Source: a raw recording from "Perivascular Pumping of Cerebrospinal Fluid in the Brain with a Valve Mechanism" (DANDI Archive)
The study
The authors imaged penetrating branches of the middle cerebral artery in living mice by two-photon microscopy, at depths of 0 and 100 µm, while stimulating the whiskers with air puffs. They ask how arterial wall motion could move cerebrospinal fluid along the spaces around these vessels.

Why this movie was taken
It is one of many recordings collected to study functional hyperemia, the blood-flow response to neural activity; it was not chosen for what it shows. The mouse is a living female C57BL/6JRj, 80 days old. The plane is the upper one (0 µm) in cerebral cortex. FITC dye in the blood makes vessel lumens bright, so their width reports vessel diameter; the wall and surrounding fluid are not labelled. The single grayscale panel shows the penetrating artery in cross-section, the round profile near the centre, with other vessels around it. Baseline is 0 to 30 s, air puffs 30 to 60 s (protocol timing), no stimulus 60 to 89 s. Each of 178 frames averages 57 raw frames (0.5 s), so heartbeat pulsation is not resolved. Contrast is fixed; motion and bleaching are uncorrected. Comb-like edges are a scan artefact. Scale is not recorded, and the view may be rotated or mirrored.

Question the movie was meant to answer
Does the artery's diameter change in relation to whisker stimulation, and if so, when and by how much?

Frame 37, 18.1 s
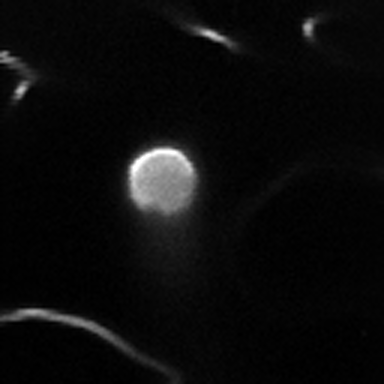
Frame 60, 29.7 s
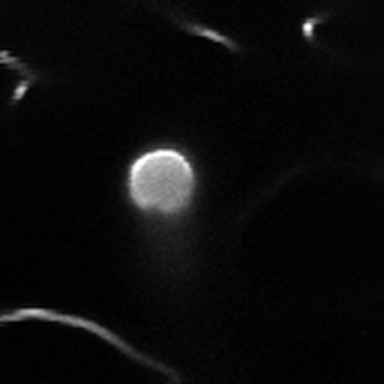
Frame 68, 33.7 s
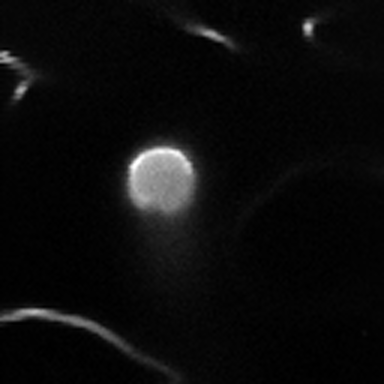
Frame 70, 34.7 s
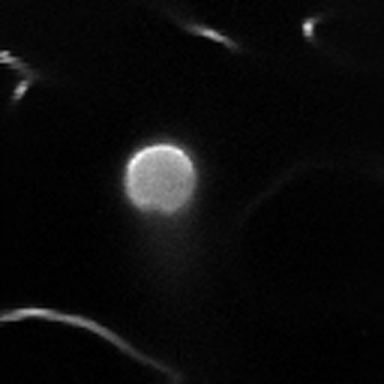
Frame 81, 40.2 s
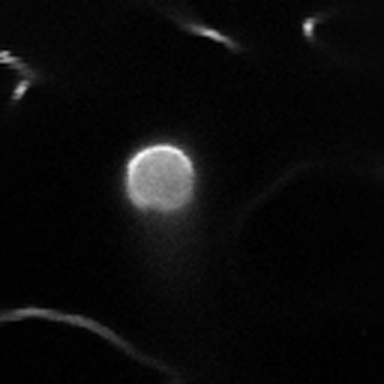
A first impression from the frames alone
Different lateral walls lead in unprompted and puff-period dilations. Seen: in the unprompted widenings near 18 and 71-73 s, one lateral wall moves out while the other stays nearly fixed. In the puff-period widenings near 35 and 48 s, the other lateral wall moves most. The plasma-rimmed flank moves out in all four, and neighbouring vessels hardly move. Inference: fixed tissue tethering alone would give the same asymmetry each time, so the two kinds of event may relax different parts of the muscle ring or differ in added local tissue displacement. If real, the perivascular space would be compressed on different sides in different states. With only two events of each kind and shifts of a few per cent of the width, a small puff-linked tissue shift added to a fixed asymmetry remains a strong alternative.

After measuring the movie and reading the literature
One brain artery widens toward different sides
In one artery of one mouse, all three clear unprompted widenings in two recordings pushed out the right wall, while all four widenings during whisker puffs moved the left wall at least as much (two of them clearly more), but two other mice did not show the switch and its cause was not tested.

A penetrating artery does not have to widen evenly. What speaks against a general rule comes first: 0 of 2 other testable mice show the switch, one puff event of this vessel at 100 µm has the wrong sign, and the 47 s event is only about 1.4 SD of drift. Tests of cause, which need a wall or tissue label, the pial feeder and actual puff times, cannot be run on these files.

What is seen is narrower and firm. In this vessel at 0 µm, across two recordings, 3 of 3 rule-detected unprompted events moved the right wall farther (R-L +3.31, +1.49, +2.88 px). All 4 puff-period events moved the left wall farther, 2 strongly (-2.51, -2.85) and 2 weakly (-0.71, -0.66). Three displayed px are one native px. Including 100 µm, 9 of 10 events have the predicted sign. The upper flank moved out in all four main events, most in puffs.

The first reader's leading rival was a small tissue shift on a fixed asymmetry. Neighbouring vessels shifted at most 0.33 px, and in puffs moved right, opposite to the extra left motion; at nearly equal radius the lumen leaned right at 22 s and left at 45 s. Profiles correlate within each kind and poorly across kinds. So a single fixed asymmetry fails here.

Could processing have made it? There is no projection. Each frame averages 0.5 s, which hides heartbeat and any faster order of the walls, so 'lead' means distance, not time. Enlargement and gamma are constant; six thresholds and both scan-line parities agree in sign. A single plane through a tilted vessel can turn axial motion into sideways motion. Some neighbours brighten in puffs and some dim in the main unprompted events, so a contribution is open; yet in the second recording neighbours were steady at 18 s while the right wall moved 3.8 px and the left 0.7.

The cause is inferred. Widening plus a rigid shift fits most of each profile (R2 0.89-0.97 in the main movie, 0.73-0.99 in the second). I therefore favour displacement of the lumen by its feeder or local tissue over separate relaxation of muscle flanks, which remains untested. 'Unprompted' rests on protocol timing.

The nearest paper opened, PMC7441569, shows dilating penetrating arterioles pushing nearby tissue. Left as new is the change of side between events in one vessel. The source paper was not found.

Deciding test: image this vessel with wall or endfoot label in a short z-stack including the pial feeder, over many timed puffs and unprompted events.

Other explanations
1. Two flanks of the muscle ring relax separately (about 10%). For: the left wall stays out to about 65 s after the right has returned. Against: widening plus rigid shift already fits most of each profile. Untested: no wall or muscle signal.

2. One fixed asymmetry scaled by dilation (below 5% for this vessel). For: the top moves in all four main events; it suffices for mice 313 and 310. Against: cross-kind profile correlations -0.46 to +0.37, different shapes at equal radius.

3. Fixed asymmetry plus whole-field puff-linked tissue shift (about 5%). For: a small shift exists. Against: at most 0.33 px, directed right, and removed by registration. A shift of unlabelled tissue beside the artery is not excluded and belongs to the best explanation.

4. Axial shift of a tilted vessel in a single plane (about 15%). For: in the two strongest puff events several neighbours brightened (up to 18%) and the trail shows tilt, so part of the upward motion could be this. Weaker opposite changes: T and TR dimmed 8-11% at 18 s and neighbours dimmed 4-8% at 72 s in the main movie. Against: in rec_16006602 at 18 s neighbours changed no more than 1.6% yet R moved 3.8 and L 0.7 px; the trail is mostly vertical, the switch horizontal.

5. Edge, brightness or scan artefact (below 5%). For: lumen core dims 4-14% in puff events. Against: six thresholds and both row parities agree in sign.

6. Chance or slow state rather than stimulus kind (about 15%). For: few events, sharing one vessel and session, two puff events weak. Against: right-led events lie both before and after the puffs, and two recordings agree.

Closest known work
PMC7441569 (passages opened): nearest. Two-photon imaging of penetrating arterioles with labelled neurons shows dilation displacing nearby tissue radially by 20-80% of wall displacement; it notes perivascular spaces can be eccentric but models a symmetric cylinder. Same: vessel type, dilation, coupling to tissue. Left as new: a lumen that leans to different sides in unprompted and puff-period dilations of one vessel; no per-side comparison was seen in the passages read.

PMC9941497 (passages opened): lumen and endfoot diameters by sleep state, with perivascular distance exported for each side. Different: line scans; no side difference by state in the passages read.

PMC7771676 (passages opened): models rigid artery motion added to wall expansion. Same: widening plus shift. Different: simulated, cardiac, surface artery.

PMC10849963 (passages opened): axon junctions on arteriolar muscle dilate arterioles; a lead for flank control only, no one-sided dilation in the passages read.

PMC6242982 (passages opened): arterial wall motion and perivascular flow; no asymmetry in the passages read.

PMC9481242 (passages opened): treats opposite-signed walls in a difference image as an XY shift, the caution that applies here.

PMC10336390, PMC12567072 (passages opened): endfoot valve theory; no wall asymmetry in the passages read.

PMC8270975 (not opened; title and opening only): whisker-evoked vascular timing.

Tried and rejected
Fixed single asymmetry: rejected for this vessel, but adequate for mice 313 and 310. Whole-field tissue shift: too small and in the wrong horizontal direction. Threshold, rim-brightness or scan-line artefact: all settings and both row parities agree in sign. Focus change as sole cause: not supported by one clear unprompted event; a contribution in puffs stays possible. A right-led early phase inside the 34 s puff event: right and left are equal when rebased frame by frame, so not claimed. 47 s as a secure left-led event: withdrawn, about 1.4 SD of drift. A switch in other mice: 0 of 2 testable.

